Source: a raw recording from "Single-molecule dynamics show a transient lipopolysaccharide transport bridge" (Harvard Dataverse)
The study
The authors label one subunit (LptA, B, C, D or E) of the machine that carries LPS from the inner to the outer membrane of bacteria, inferred to be live Escherichia coli, and film single molecules by TIRF, which lights only the side of each cell next to the coverslip.

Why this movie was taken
It is one of many tracking recordings made for each subunit; this one is of untreated cells with no recorded stimulus. Yellow to white is labelled LptD, the outer-membrane barrel (tag and exact dye unknown). Blue is cell bodies from one inverted phase-contrast still taken about 30 s earlier and repeated in every frame, so it cannot show change and may be slightly offset. The 150 frames are 0.10 s apart (0 to 15.2 s), the start of a 41 s recording. The crop is 30.7 µm wide, chosen for many spots, at 0.080 µm per pixel. It is lightly smoothed, with a static background subtracted and fixed contrast, and no bleach or drift correction. Spots are diffraction-limited; they can vanish by bleaching, blinking or leaving the lit zone, and some may be dye on the glass.

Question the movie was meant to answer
Where do labelled LptD spots appear, do they move or stay in place, and how long does each remain visible?

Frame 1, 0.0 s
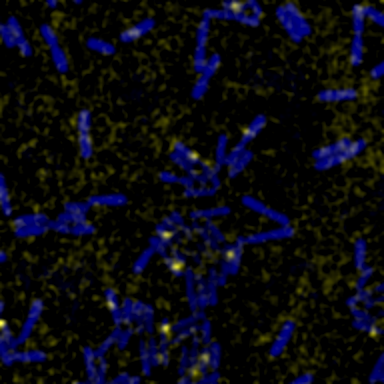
These rod-shaped bacteria, inferred to be E. coli, must keep supplying lipopolysaccharide (LPS) to their outer surface, where it forms the barrier that keeps out many toxic compounds. Other work shows how: the ATP-driven LptB2FGC complex extracts LPS from the inner membrane and pushes it along a periplasmic bridge of LptA to LptD, a barrel plugged by the lipoprotein LptE, which inserts LPS into the outer leaflet. LptD is therefore the fixed address at which a bridge must dock. Outer-membrane barrels generally move little, because the surrounding membrane is crowded and stiff, so LptD might be expected to stay within a small patch. Tracking individual labelled copies tests that and shows how long each stays visible.

At this first moment the untreated cells lie singly or in crowded clusters, and one isolated rod narrows near its middle, perhaps before division. Only about a dozen clear LptD spots stand out, mostly on or beside clustered cells, while many rods have none. That suggests sparse labelling or detection, not cells without LptD, which is essential in E. coli. Some brighter spots could hold several molecules, and those at cell edges or in gaps could be dye on the glass. One frame cannot reveal mobility.

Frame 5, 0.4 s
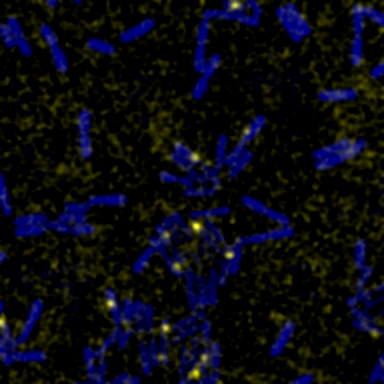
LptD is holding its position across these untreated cells: nearly every clear spot stays within about 0.1 µm of where it began. A protein diffusing freely at about 1 µm²/s would typically have travelled over a micrometre in 0.4 s, so these copies are not roaming that fast. That fits barrels confined in a crowded outer membrane, but it is too short to separate true anchoring from slow diffusion, and dye stuck to the glass would look equally still.

The molecules differ more in appearance and loss than in position. A faint signal on a second, unpinched isolated rod, present at 0.0 s, is lost by 0.1 s; bleaching, blinking or motion too fast for one exposure could each end it. Inside the central cluster, a bright spot appears between 0.3 and 0.4 s with no visible approach. New LptD assembly is an unlikely cause of such an abrupt onset; probably a dark dye recovered, or a labelled molecule or stray dye entered the lit zone. The left-flank copies vary in brightness, but little beyond the frame-to-frame noise of this recording, so no dye loss can be read from them.

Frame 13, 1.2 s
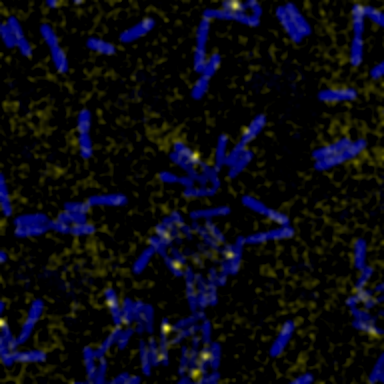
Most labelled LptD keeps its place for another 0.8 s, so the confinement now covers more than a second. The persistent spots around the central cluster, in the lower clusters and at the upper edge stay within about 0.1 µm. Slow free diffusion at 0.01 µm²/s would typically carry a molecule about 0.2 µm since the start, so these copies move more slowly than that, or are held in small patches. Crowding among outer-membrane proteins, attachment to LptA bridges, or dye stuck to the glass could each explain this. In other work, single FepA barrels were confined to patches about 0.18 µm in radius (PMC5147803), so trapping on this scale is not peculiar to LptD.

The bright newcomer inside the central cluster was brief: it drops sharply between 0.5 and 0.7 s, returns weakly from 0.8 to 1.0 s within about 0.3 µm of its first position, then is lost by 1.1 s. Its weak return favours blinking or partial entry into the lit zone, and its loss does not mean LptD disassembled. The steady copies on the cluster's flanks show no dimming that clearly exceeds frame-to-frame noise.

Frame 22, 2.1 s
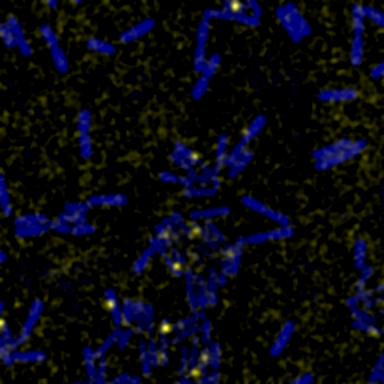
LptD remains confined as the record passes two seconds. The persistent copies at the upper edge, around the central cluster and in the lower clusters each lie within about 0.1 µm of where they were 0.9 s ago. Free diffusion at 0.01 µm²/s would typically give nearly 0.3 µm over the whole 2.1 s, so slower motion or trapping in small patches looks more likely, although dye stuck to the glass still fits.

Inside the central cluster, a spot emerges faintly at 1.4 s, is clear by 1.5 s, and holds within about 0.1 to 0.15 µm to 2.1 s. It lies only about 0.2 µm from the average position of the newcomer lost at 1.1 s, so one blinking molecule retained in a small patch is the simplest reading; a second dye close by is possible. Its host cell is unclear.

On the cluster's right flank, a spot loses about a third of its signal between 1.5 and 1.7 s and stays at that lower level in the same place. Probably one of several dyes went dark, or one dye is blinking within the exposures; LptD need not have left.

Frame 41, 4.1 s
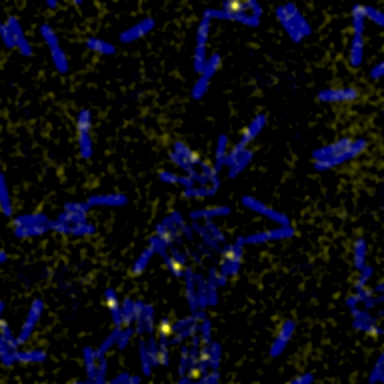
LptD's confinement now holds past four seconds. The persistent copies at the upper edge, on the central cluster's left flank and in the lower clusters lie within about 0.1 µm of where they were 2 s ago. Free diffusion at 0.01 µm²/s would typically give nearly 0.3 µm in that time, so these copies are either several-fold slower or trapped in small patches. That would suit a barrel serving as a stable docking site for LptA bridges, but the movie does not show bridges, and dye stuck to the glass remains possible.

Dye behaviour changes the signals at fixed sites. The bright spot between the lower clusters jumps about 1.6-fold at 3.4 s and stays there, probably because a second emitter lit beside a steady one. The upper-edge spot falls to roughly half from 3.2 to 3.8 s and recovers in place within a frame, and the right-flank spot is back to full brightness by 2.3 s. The signal inside the central cluster is gone by 2.3 s.

Elsewhere, signals flash for a single 0.1 s frame: on the second isolated rod at 2.6 s, and brightly on the leftmost paired rods at 4.0 s. Such flashes may be blinking dyes or LptD too mobile to stay in focus as a spot.

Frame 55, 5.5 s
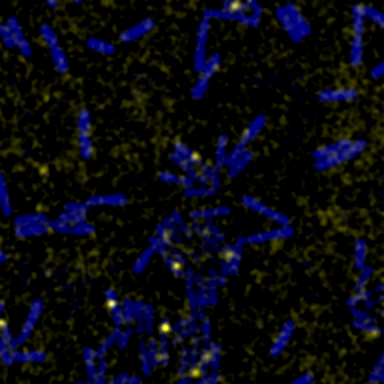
LptD still shows no net travel: over another 1.4 s, the copies on the central cluster's flanks, at the upper edge and in the lower clusters stay within about 0.1 µm. Their displacement is no larger than over the preceding 2 s, whereas free diffusion would keep spreading them. That favours trapping in a small patch over slow wandering, though shifts this small approach the localization error. Crowded barrels or docked LptA bridges could hold LptD this way.

The bright spot between the lower clusters falls back by 4.8 s to about the level it had before 3.4 s, ending a bright spell of about 1.4 s, and rises only modestly again from 5.1 s. A temporary addition above a steady level suggests at least two emitters at one site, one of them blinking, and shows no LptD leaving or being replaced. Because the spot lies at the margin of a cell outline that may be offset, it could be dye on the glass; its stillness is therefore weak evidence for anchored LptD.

The leftmost paired rods flash again at 5.2 and 5.3 s, at positions about 0.6 µm apart in successive frames. One mobile molecule or two blinking ones could produce this, and it is unlike the trapped copies.

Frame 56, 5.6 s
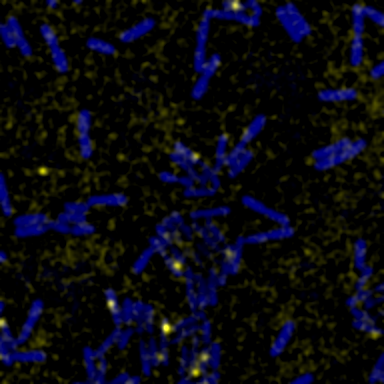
A fluorescent particle brightens on apparently bare glass, and it probably does not report LptD working in a cell. It lies about 3 µm from the nearest cell outlines, to the left of the isolated narrowed rod. It has been visible at this place since 5.4 s and is clearly brighter at 5.6 s. A small offset of the cell image could not bridge that gap. Stray dye, or labelled protein or membrane debris settling or blinking on the glass, is the likeliest source, though a cell that arrived after the still was taken cannot be excluded. This directly supports the earlier caution that a still, bright spot need not be anchored LptD, so overlap with a cell matters as much as stillness.

Among the cell-associated spots, most LptD keeps its place. Brightness differences on the central cluster's flanks over this one 0.1 s step are within measurement noise.

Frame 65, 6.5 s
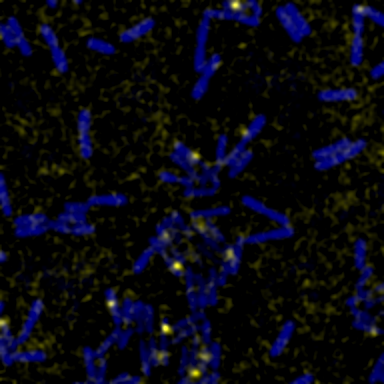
The particle on bare glass shines only briefly, whereas the cell-associated LptD stays put. The particle is already weak at 5.7 s, flickers faintly at about the same place until 6.4 s, and hardly stands out at 6.5 s. Its bright phase lasted about 0.3 s, which fits a blinking or bleaching dye, or loosely held debris that detached.

The copies on the central cluster's flanks, in the lower clusters and at the upper edge still lie within about 0.1 µm of where they were 0.9 s ago, in keeping with trapping. In the fan-shaped group above, the copies on its rods also hold their sites, visible since the start; their small frame-to-frame changes are noise, not separate arrivals. Because these sites overlap cell outlines, confined LptD is a reasonable reading, though dye beneath the cells is possible.

On the leftmost paired rods a weak signal shows at 6.3 and 6.4 s, roughly 0.8 µm along from the flashes of 5.2 and 5.3 s. That again hints at a molecule that is not held at one site, although the dark gap prevents a track.

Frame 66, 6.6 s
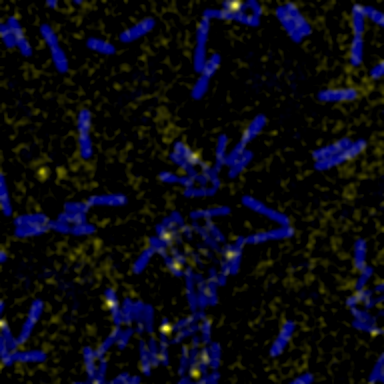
A fluorescent particle lights up again on bare glass left of the isolated narrowed rod, absent at 6.5 s and clear at 6.6 s, about 3 µm from the nearest cell outlines. It apparently lies at or close to the site of the earlier particle, so one object blinking there is now likelier than debris that detached, as I suggested before; a second particle landing nearby remains possible. With no cell outlined beneath it, this is probably stray dye or shed labelled material, not LptD at work in a cell. It also shows that a dark spell need not mean a molecule has left.

The cell-associated LptD keeps its place at the upper edge, on the central cluster's flanks and in the lower clusters. On the left flank, the lower copy dims while the upper one brightens, but one 0.1 s step is within their usual flicker and shows no exchange between sites.

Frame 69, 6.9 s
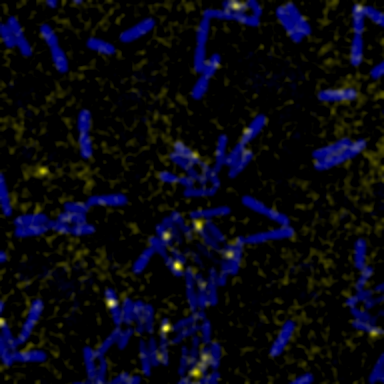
A labelled LptD molecule, or a dye near one, becomes visible again at the upper side of the central cluster: nothing stands out there at 6.7 s, a spot is present at 6.8 s, and it is brighter in place at 6.9 s. It lies within about 0.3 µm of the newcomer first seen at 0.4 s, so one retained molecule whose dye had gone dark is plausible, although another dye in the same small patch would look alike. It has no visible approach path, which makes new barrel assembly unlikely. It lies just below a rod's outline, close to neighbouring cells, so its host is uncertain and dye on the glass remains possible.

On the second, unpinched isolated rod, a bright signal flashes at 6.8 s and is gone at 6.9 s. This cell stands alone, so the flash probably comes from labelled material in it; its briefness fits either a blinking dye or LptD that moves too fast to hold a spot.

The bare-glass particle stays lit from 6.6 to 6.9 s within about 0.1 µm of one place, so it can mimic the stillness of trapped LptD for several frames with no cell outlined beneath it. The persistent copies keep their sites, with no sign of travel.

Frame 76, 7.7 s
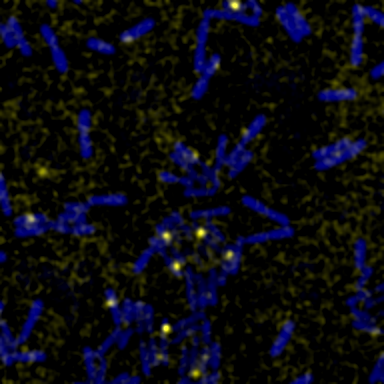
Most labelled LptD stays put, but two signals break the pattern. At the upper side of the central cluster, the spot fades after 6.9 s; a spot emerges by 7.4 s about 0.4 µm away and moves a further 0.25 µm, deeper into the cluster, by 7.7 s while it brightens. That exceeds the roughly 0.1 µm scatter of the persistent copies on the cluster's flanks. Movement while lit makes one loosely held molecule plausible, though two nearby dyes changing balance remain possible.

On the leftmost paired rods, a clear signal at 7.4 s is smeared at 7.5 s and sharp again at 7.7 s about 0.6 µm farther along the rod. One molecule diffusing at very roughly 0.5 to 1 µm²/s would do this, far faster than the trapped copies; two molecules lighting in turn cannot be excluded. The second isolated rod also flashes again, at 7.0 and 7.7 s, at sites about 0.7 µm apart.

The copy at the left margin of the field, bright since the start, is lost between 7.2 and 7.4 s without visible departure, as bleaching or blinking would produce. The bare-glass particle flickers in place, now lit for about a second, so duration alone cannot identify LptD.

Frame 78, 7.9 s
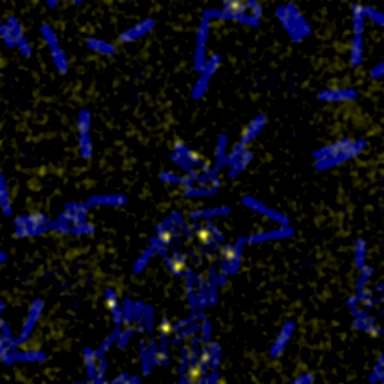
The LptD signal inside the upper part of the central cluster is mobile while lit. Its centre shifts about 0.3 µm in 0.2 s, mostly between 7.8 and 7.9 s, whereas most copies on the cluster's flanks move roughly 0.1 µm or less; since 7.4 s it has moved nearly 0.5 µm. This strengthens the reading of one loosely held molecule. It could be LptD not yet docked or not held by neighbours, or labelled material outside the outer membrane. Two nearby dyes changing brightness could also shift the centre, so a few more steps are needed.

The upper left-flank copy dims at 7.8 s and recovers in place by 7.9 s, a brief drop that shows no travel. On the leftmost paired rods, the moving signal is not distinct at 7.8 s and only a diffuse patch shows at 7.9 s, as expected from a fast molecule blurred over an exposure or one leaving the lit zone. The second isolated rod stays lit near its end at 7.8 s, close to its 7.7 s site.

The bare-glass particle remains bright at 7.8 s, then loses much of its signal within 0.1 s, probably another dark spell or bleaching.

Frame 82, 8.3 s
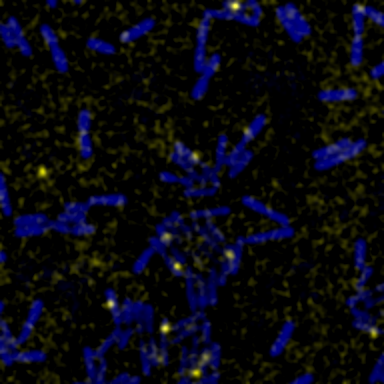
The LptD signal inside the upper part of the central cluster settles, then goes dark. After its shift up to 7.9 s, it stays within about 0.15 µm through 8.1 s, then drops nearly to background by 8.2 s and has not returned by 8.3 s. A molecule wandering inside a patch about half a micrometre across, a hop between holding sites, or a changing balance between two nearby dyes would all fit. Losing a bright signal in one step with no visible departure probably means bleaching or blinking, though exit from the lit zone is possible.

On the leftmost paired rods, a signal lights at 8.0 s about 1.2 µm farther along than at 7.7 s, then is lost. Its three sharp positions since 7.4 s advance along the rod, which suits one unanchored molecule better than several fixed dyes, although the gaps leave its identity unproven.

The bare-glass particle re-emerges weakly at 8.1 to 8.2 s and is bright at its old site by 8.3 s, so its loss around 7.9 s was a partial dark spell, not bleaching.

Persistent LptD copies on the cluster's flanks, at the upper edge and in the lower clusters keep their places. The upper left-flank copy is back near its usual brightness from 8.0 s after a brighter second, perhaps because an extra dye went dark.

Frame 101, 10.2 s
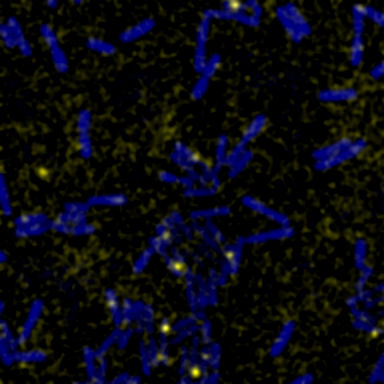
LptD stays held at its sites for another 1.9 s. Copies on the central cluster's flanks, at the upper edge and in the lower clusters remain within about 0.1 µm of where they were. The upper left-flank copy has a second brighter spell, from about 8.6 to 9.2 s, and falls back by 9.4 s without its centre moving, so repeated switching of an extra dye explains it better than arrival and loss of LptD.

A weak signal settles at the free tip of the rod that extends from the leftmost group toward the centre: it is intermittent at first and present in most frames from 9.5 s. Lasting presence at one site inside an outline suggests another confined copy, probably after a dye recovered.

Other labelled material does not stay. On the second isolated rod, a signal near one end at 9.1 to 9.2 s is bright about 0.4 µm farther along at 9.4 s, then gone. The leftmost paired rods light again at 9.0 s and at 10.1 to 10.2 s, about 1.4 µm apart.

The signal that shifted inside the central cluster does not return, so bleaching, departure or a long dark spell remain open. The bare-glass particle stays in place within about 0.1 µm; its tightness matches the LptD copies, so stillness alone cannot distinguish outer-membrane trapping from adhesion to glass.

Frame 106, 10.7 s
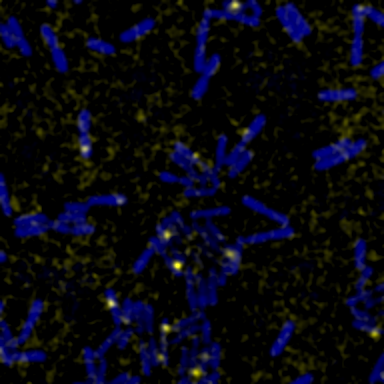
A labelled LptD molecule probably becomes visible on the isolated narrowed rod: nothing clear stands out in its lower half at 10.4 s, a faint spot shows at 10.5 s, and it brightens through 10.7 s while its centre shifts about 0.25 µm across the rod. Because this rod has no touching neighbours, its host is clearer than for the clustered spots, and the site lies between the narrowing and the cell end. Gradual brightening suggests dye recovery or entry into the lit zone, but dye beneath the cell remains possible and three frames cannot establish confinement.

The bare-glass particle weakens at 10.3 s and is gone from 10.4 s. It probably went dark or detached; no track links it to the rod about 3 µm away, so the two signals are probably separate.

The leftmost paired rods stay lit at 10.3 s and again at 10.5 s, now about 0.6 µm nearer their outer end, so that signal still does not behave like the trapped copies. Elsewhere LptD keeps its sites, and the brightness changes on the central and lower clusters do not exceed the usual noise.

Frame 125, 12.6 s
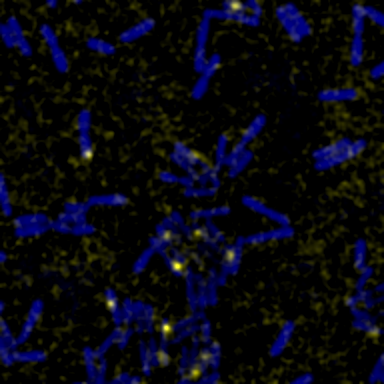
The labelled LptD on the isolated narrowed rod is less fixed than most copies. Its spot shifts about 0.3 µm by 11.0 s, partly toward the cell end, fades around 11.3 to 11.6 s while still faintly visible near the pole, and is bright again by 11.7 s. Through 12.6 s it stays in the end of the cell, about 0.5 µm from its 10.7 s site. Because the dark spells last only a frame or so, one loosely held molecule moving poleward while blinking is the simplest reading, though two molecules lighting in turn still fit. Pausing at the pole need not mean docking; the cell end also limits travel.

The leftmost paired rods now show a signal that keeps returning to their outer end, at 10.9, 11.1, 11.3, 11.8 to 11.9 and 12.3 s, within about 0.2 µm. The material that seemed mobile there may have been caught at the pole, or a second dye may be blinking.

In the upper part of the central cluster, a weak spot shows from 11.0 to 11.8 s and again at 12.6 s, about 0.3 µm from the signal lost at 8.2 s, so a long dark spell regains plausibility, though another molecule is possible.

Persistent copies keep their sites; the lower left-flank one dims briefly near 12 s and is brighter than usual from 12.4 s.

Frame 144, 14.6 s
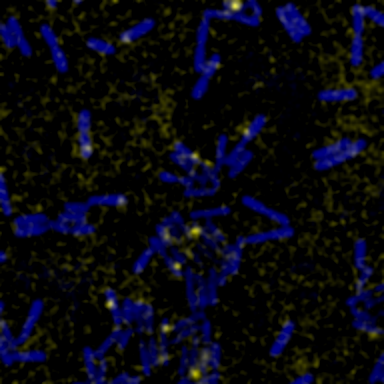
The labelled LptD on the isolated narrowed rod does not stay at the pole. Its spot dims by 13.3 s and drops out for a frame or two at a time between 13.5 and 14.2 s; from 14.3 s it is clear again, and by 14.6 s it lies about 0.5 µm back toward the narrowing, level with its 10.7 s site along the cell but about 0.3 µm across it. This weakens my poleward-drift reading: one loosely held molecule wandering within a submicron patch fits better, though two blinking molecules remain possible.

The second isolated rod lights again from 14.4 to 14.6 s, with its signal moving about 0.5 µm in that time, more than the trapped copies do in the whole interval.

In the upper central cluster, the signal of 12.6 s is gone by 12.8 s, returns faintly at 14.0 s and is bright from 14.3 s, about 0.2 µm from where it was. Return to one small patch favours a blinking dye on a retained LptD, or on the glass, over repeated arrivals.

Other persistent copies keep their sites. The right-flank copy falls to about half its brightness at 13.6 to 13.7 s and stays weak, so bleaching of one of several dyes or a longer dark spell is possible.

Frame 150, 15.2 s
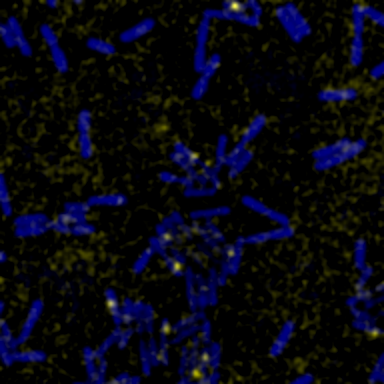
LptD's stable sites outlast its signals, as the isolated narrowed rod and central cluster show. On the rod, the spot is clear at 14.7 s, almost lost at 14.9 s, back within about 0.2 µm at 15.0 s and absent by 15.1 s. Its brief return suits one blinking molecule in a small patch, but its final loss could be bleaching or another dark spell. In the upper central cluster, the spot lit from 14.3 s wanders within about 0.3 µm, more than equally bright fixed copies, then weakens at 15.1 s and is gone by 15.2 s, with no visible departure. The second isolated rod shows its signal at one end at 14.7 s and then loses it.

The right-flank copy is slightly brighter at 15.0 to 15.2 s but remains well below its level before 13.6 s, so lasting loss of one of several dyes is still likely.

Over 15 s, most persistent cell-associated spots show no net travel, consistent with LptD trapped as a fixed docking site for LptA bridges, though the bridges are unseen and dye on glass can look as still. A small, intermittently lit minority moves within its cell. Because blinking and motion interrupt signals, spot duration does not measure how long LptD stays at a site.

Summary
In *E. coli*, other work shows LptB2FGC pushing LPS along an LptA bridge to LptD in the outer membrane, so LptD sets where each bridge must dock. In these untreated cells, most persistent labelled LptD held its place. Copies on the central cluster's flanks, in the lower clusters and at the upper edge scattered by only about 0.04 to 0.09 µm, mostly localization error, and this did not grow over 15.2 s, although free diffusion at even 0.01 µm²/s would typically carry them nearly 0.8 µm. That agrees with the immobility of outer-membrane proteins and LPS reported elsewhere (PMC11912417). Some signals dimmed and recovered in place, as the upper-edge copy did at 3.2 to 3.8 s, which suggests blinking; the right-flank copy halved at 13.6 s and did not fully recover.

A minority was less fixed. In the upper central cluster, signals lit repeatedly from 0.4 to 15.1 s within one patch about 0.8 µm across, and one bout moved nearly 0.5 µm between 7.4 and 7.9 s. On the isolated narrowed rod, a spot moved about 0.5 µm toward the pole and back between 10.7 and 14.7 s. On a second isolated rod and the leftmost paired rods, brief signals lit at scattered places along the cells, one advancing almost 2 µm from 7.4 to 8.0 s. A particle on bare glass, lit intermittently from 5.4 to 10.3 s, looked as still as trapped LptD. No bridge or LPS transfer was visible.

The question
The movie answers this partly. Labelled LptD appears mainly on or beside clustered cells, with few clear spots on isolated rods. Most persistent spots stay in place: compare 0.0, 4.1, 6.9, 10.2 and 15.2 s. Motion shows at 7.4 to 8.0 s, 9.1 to 9.4 s and 10.5 to 15.0 s, but dark gaps or neighbouring dyes leave those tracks uncertain.

Visibility ranges from single 0.1 s flashes (4.0 and 6.8 s), through just under 1 s (1.4 to 2.2 s) and about 7 s (the left-margin copy, lost near 7.3 s), to the whole 15.2 s. These are signal durations; blinking, bleaching, fast motion and the movie's end prevent reading them as binding times. The bare-glass particle (6.9 and 10.2 s) shows that stillness alone cannot prove anchoring.

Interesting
1. Some LptD sites switch between brightness levels without going dark: the spot between the lower clusters rose about 1.6-fold from 3.4 to 4.7 s, and the right-flank copy halved at 13.6 s. They could hold several LptD copies grouped in one patch; clusters of LptD have been reported by antibody imaging (PMC11912417). Aggregated dye is the alternative, and my confidence in grouping is low. Counting bleaching steps against a single-dye standard, or two-colour labelling of LptD, would test it.

2. The signals that moved may represent a loosely held pool, perhaps LptD not docked to LptA or not yet in the outer membrane, beside a trapped majority. The fastest moved at very roughly 1 µm²/s. Confidence is low, with about four cases, all intermittent. Tracking the full 41 s across many cells with a longer-lived dye, then depleting LptA or blocking its contact with LptD, would show whether docking sets mobility; fixed cells would give the localization error, and untagged cells would show whether the flashes are LptD at all.

3. Persistent signals concentrate in crowded groups, while many isolated rods look dark and the two that lit most did so with moving or intermittent signals. Crowding could affect labelling or expose more membrane to the lit zone, or dye could lodge between cells. Real differences in LptD abundance are less likely, and the crop was chosen for spots. Spots per cell area across whole fields, with a membrane stain and untagged cells given the same dye, would separate these.

